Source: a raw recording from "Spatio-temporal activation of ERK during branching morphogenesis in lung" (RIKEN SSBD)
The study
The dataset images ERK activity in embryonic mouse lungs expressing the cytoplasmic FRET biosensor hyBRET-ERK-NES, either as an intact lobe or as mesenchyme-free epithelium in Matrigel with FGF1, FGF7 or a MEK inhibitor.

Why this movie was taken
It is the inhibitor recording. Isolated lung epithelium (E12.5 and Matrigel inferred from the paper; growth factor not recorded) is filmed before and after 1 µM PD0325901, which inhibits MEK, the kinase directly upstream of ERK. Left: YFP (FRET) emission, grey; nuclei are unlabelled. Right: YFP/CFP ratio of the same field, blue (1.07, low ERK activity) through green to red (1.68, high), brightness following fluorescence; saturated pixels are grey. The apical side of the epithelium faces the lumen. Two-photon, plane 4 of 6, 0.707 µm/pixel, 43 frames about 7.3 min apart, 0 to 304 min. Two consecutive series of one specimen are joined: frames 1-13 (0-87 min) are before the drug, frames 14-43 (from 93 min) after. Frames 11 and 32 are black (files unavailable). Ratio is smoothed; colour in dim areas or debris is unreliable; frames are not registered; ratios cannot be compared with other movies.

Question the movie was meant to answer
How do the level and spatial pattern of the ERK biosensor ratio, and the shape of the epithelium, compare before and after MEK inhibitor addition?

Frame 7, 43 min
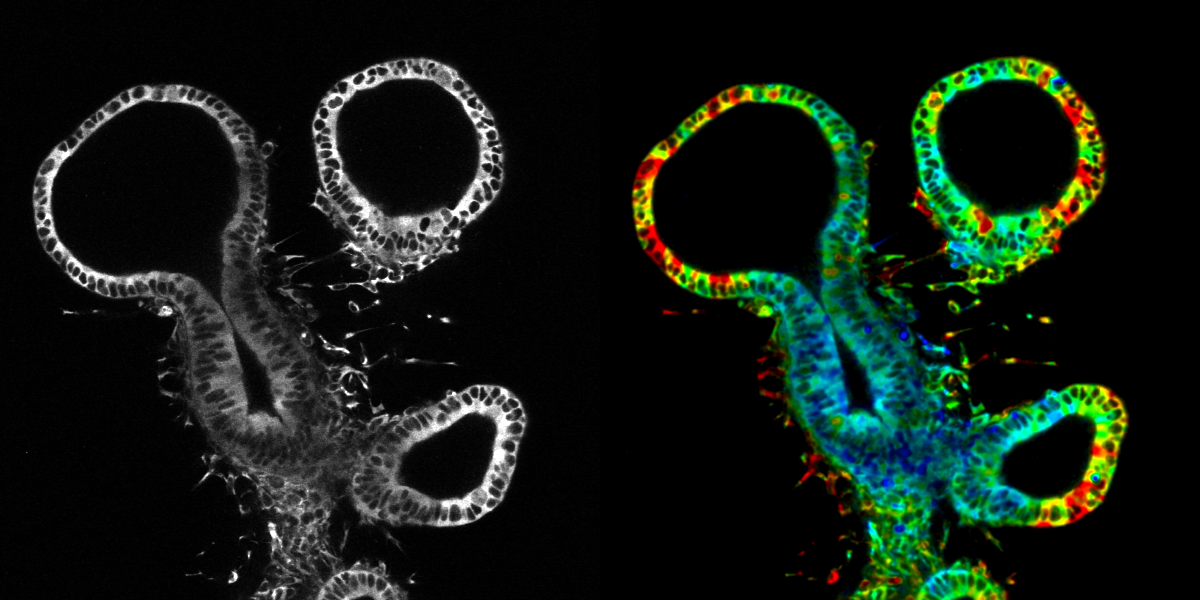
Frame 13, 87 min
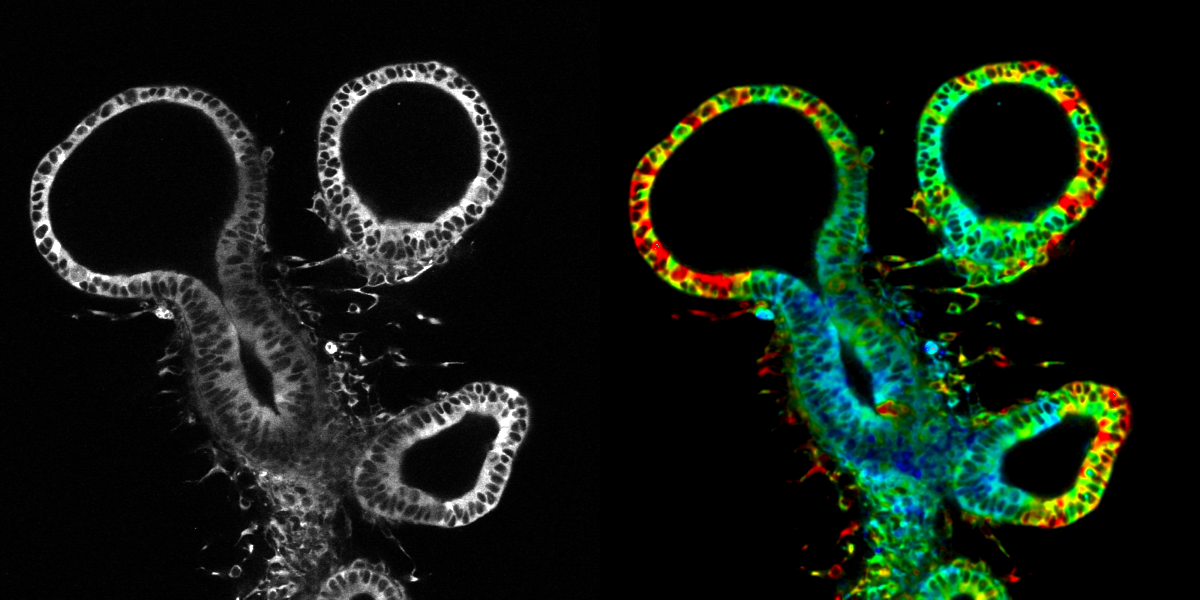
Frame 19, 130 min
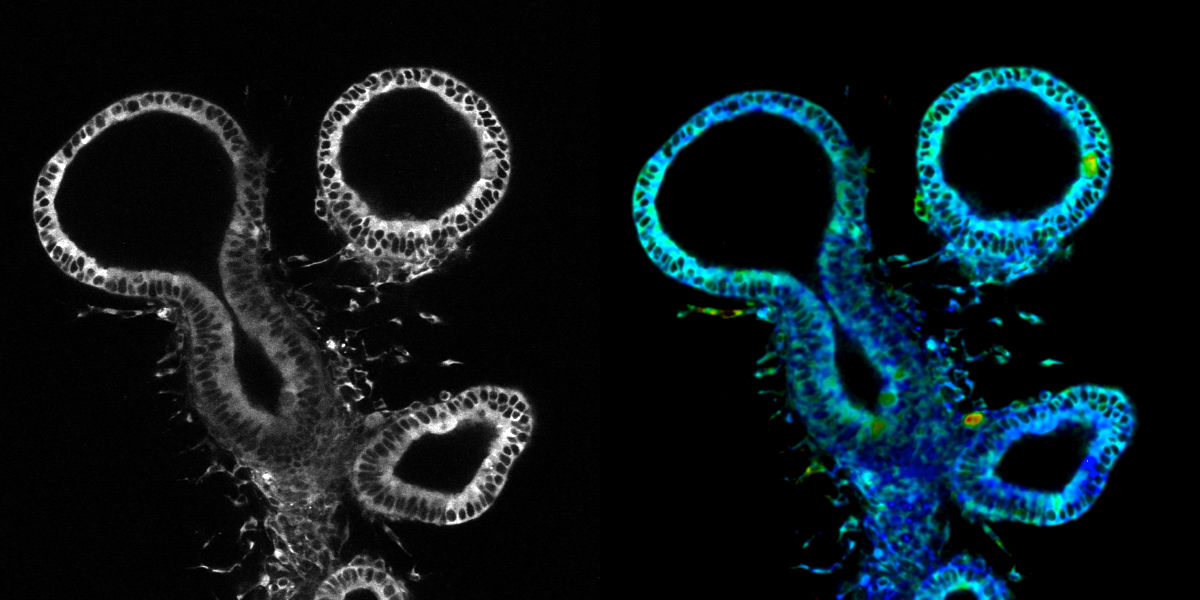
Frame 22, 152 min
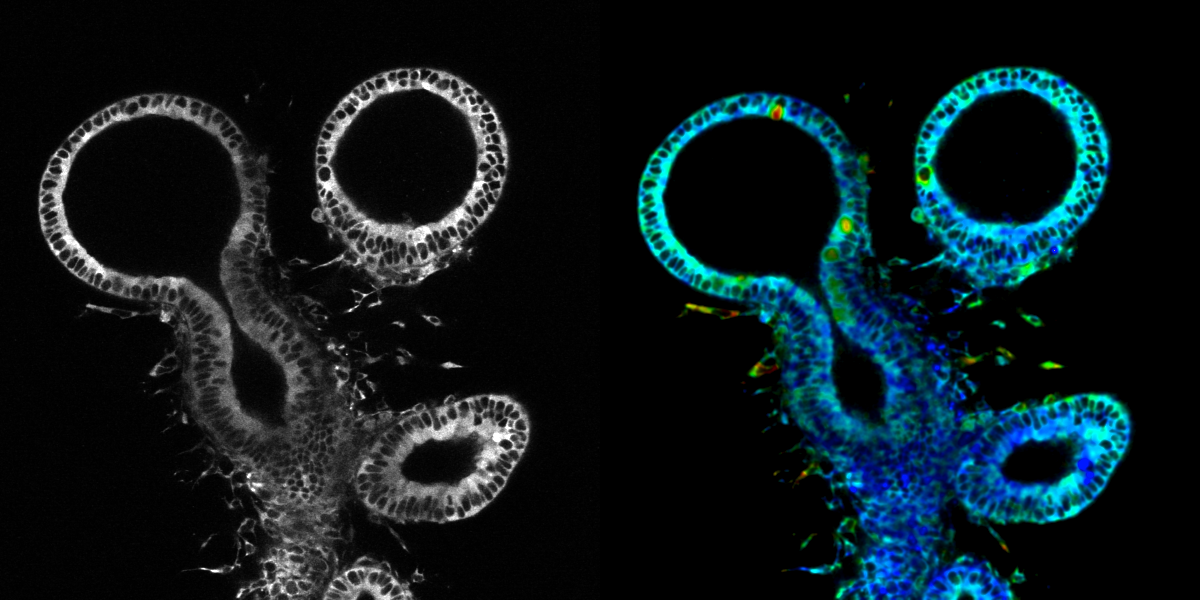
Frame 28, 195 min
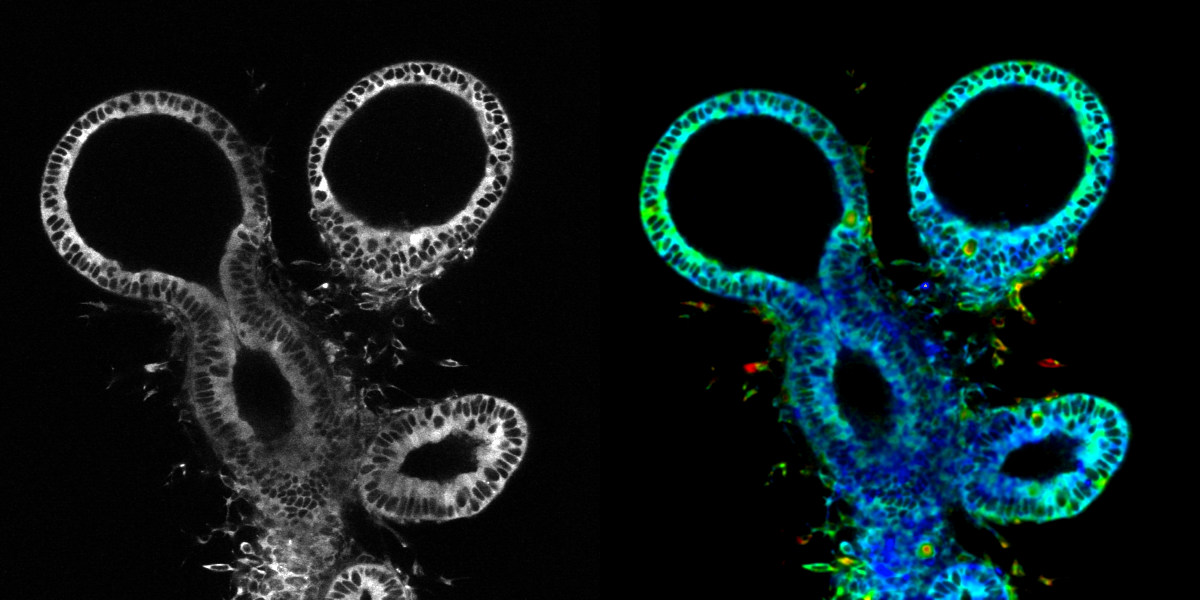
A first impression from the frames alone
A burst of mitosis-like flashes across separate tissues about 15 min after drug addition. At 109 min roughly ten scattered, mostly hole-free cells are raised at once: three in a row in the bud wall, three in the ring and several around the stalk lumen. At 116 min and in later frames only a few are visible at a time. The notes explain single flashes as probable mitoses with Cdk1 acting on the sensor, but not why so many coincide. The fallen background helps unmask them, yet it is still low at 116-152 min when fewer are seen. Medium exchange, brief cooling or removal of the chamber could have partly synchronised late-G2 cells, or acute MEK block could briefly prolong mitosis. This is a visual count in one plane.

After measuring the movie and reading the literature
Drug unmasks dividing cells; no unique burst
About 15 minutes after the MEK inhibitor, roughly ten bright, round, apparently dividing cells stand out at once in one specimen, but an equally large cluster appears about 100 minutes later and such cells would mostly have been hidden before the drug, so this is most likely ordinary cell division seen against a background that has just gone dark.

Tests that cannot be run come first: there is no vehicle control, no DNA marker, no replicate and no access to the other five planes. One specimen in one plane cannot show what caused any clustering.

When MEK is blocked, the tissue ratio collapses within three frames (median 1.344 to 1.173, frames 14-17). Single cells are left standing out, and the first reader was right that many do so at 109 min: 10 detected, 8 strong, in the bud wall, ring and stalk. They look mitotic: round, without a dark nucleus, mostly near the lumen, and a few seem to divide; 52 of 54 tracks span one to three frames. Mitosis and Cdk1 remain inferences.

The burst is not singular. Frames 29-31 hold 7, 8 and 6 strong flashes, against 8, 6 and 3 in frames 16-18; with track linking frame 30 exceeds frame 16 at 5 of 5 settings, and the cells are plain to the eye. Flashes scattered at random give a peak as high as frame 16's in 31-52% of trials. Frame 16 tested alone is unusual (p about 0.01-0.02), but it was chosen because it looked striking and is the first frame with a low background.

Nor can the absence before the drug be trusted. I transplanted the strong flashes of frames 16-18 into other frames and reran the detector: it found 22 of 115 in pre-drug-state frames, 9 of 17 in frame 15, and 39 of 45 in later frames. Mitosis-like cells are visible in YFP before the drug, and some frame-16 cells already had swollen, apical nuclei at 101 min.

Against this reading: masking does not explain the decline after frame 16, when the background stays low; that part is attributed to chance only because a similar cluster recurs. By local excess alone, 12 of 17 flashes would have cleared the pre-drug background. Blind YFP labelling gave 1.9 cells per frame up to frame 14 and 2.5 later, but 0.75 and 2.0 with strict labels, from a detector trained on post-drug frames.

Processing matters: the smoothed ratio and fixed, clipped colour scale (about 4% of tissue at the red limit before the drug) add to the masking, and a single plane samples few mitoses, so counts fluctuate. Neither creates the cells, which are present in YFP.

The other movie has no drug step. The source paper was not found. The nearest paper opened links ERK bursts with G2/M in skin. 'Artefact' refers to the apparent burst, not to the cells.

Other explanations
1) Handling or medium exchange partly synchronised late-G2 cells (about 10%). For: timing at the series join and a relative trough after it (2-3 strong flashes per frame, frames 18-22). Against: similar peak at frames 29-31 with no recorded handling; some cells already preparing at frame 15. Vehicle test cannot be run. 2) MEK inhibition acutely promotes entry or prolongs mitosis (about 7%). For: timing only, and the strict YFP labels (0.75 v 2.0). Against: 52 of 54 post-drug tracks span 1-3 frames, counts fall while drug remains; pre-drug durations were not measured, so prolongation is not excluded. 3) Cells slow to lose ERK activity rather than mitoses (about 5% as main cause; likely contributes at frame 15 and to weak stalk spots). For: onsets at frame 15 while the background is still falling. Against: hole-free round form and flashes arising after the fall. 4) Focus or splice artefact: unlikely; mean YFP is continuous across the join (24.0, 23.3, 22.8).

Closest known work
Nearest opened: PMC4337632 (keyword passages): ERK FRET in mouse skin; ERK bursts associated with G2/M, and PD0325901 cancelled a TPA-induced rise in S/G2/M cells. Same: sensor family, cell-cycle link, inhibitor. Differs: multicellular ERK bursts over hours, not single cells staying high under MEK block. PMC11364422 (keyword passages): ERK FRET in E12.5-E14.5 mesenchyme-free lung epithelium with FGF10; passages read show no mitotic flashes or MEK inhibitor. PMC7935486 (keyword passages): 1 µM PD0325901 lowers EdU in cochlea over 2 days. PMC3926607, PMC6387119 (opened): no match for mitosis or Cdk1 terms. PMC7564076 (not opened): PLK1 reporter. Cdk1 sensitivity of EKAR-type sensors (Ponsioen and colleagues) is remembered, not found by searches. What is left as new: nothing established; only an untested chance of a brief post-drug rise in mitoses.

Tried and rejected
Plain ratio-blob counting before the drug gave 14-31 blobs per frame at threshold 0.13 for frames 1-13, dominated by ERK heterogeneity. A YFP-only random forest (blocked out-of-fold patch AUC 0.93; 5 of 8 strong flashes recovered in frame 16 at threshold 0.45, many false positives) was too imprecise alone. I labelled its 142 candidates by eye with frame hidden: broad labels 1.9 per frame in 8 frames up to 14 v 2.5 in 8 later; strict labels 0.75 v 2.0, which goes against my reading. 18 of 20 broadly labelled later cells also had a ratio flash. The classifier was trained only on post-drug frames, so this does not settle the rate. Judging masking by local excess alone (12 of 17 visible) was replaced by the transplant test. Flashes in the other movie were not counted.

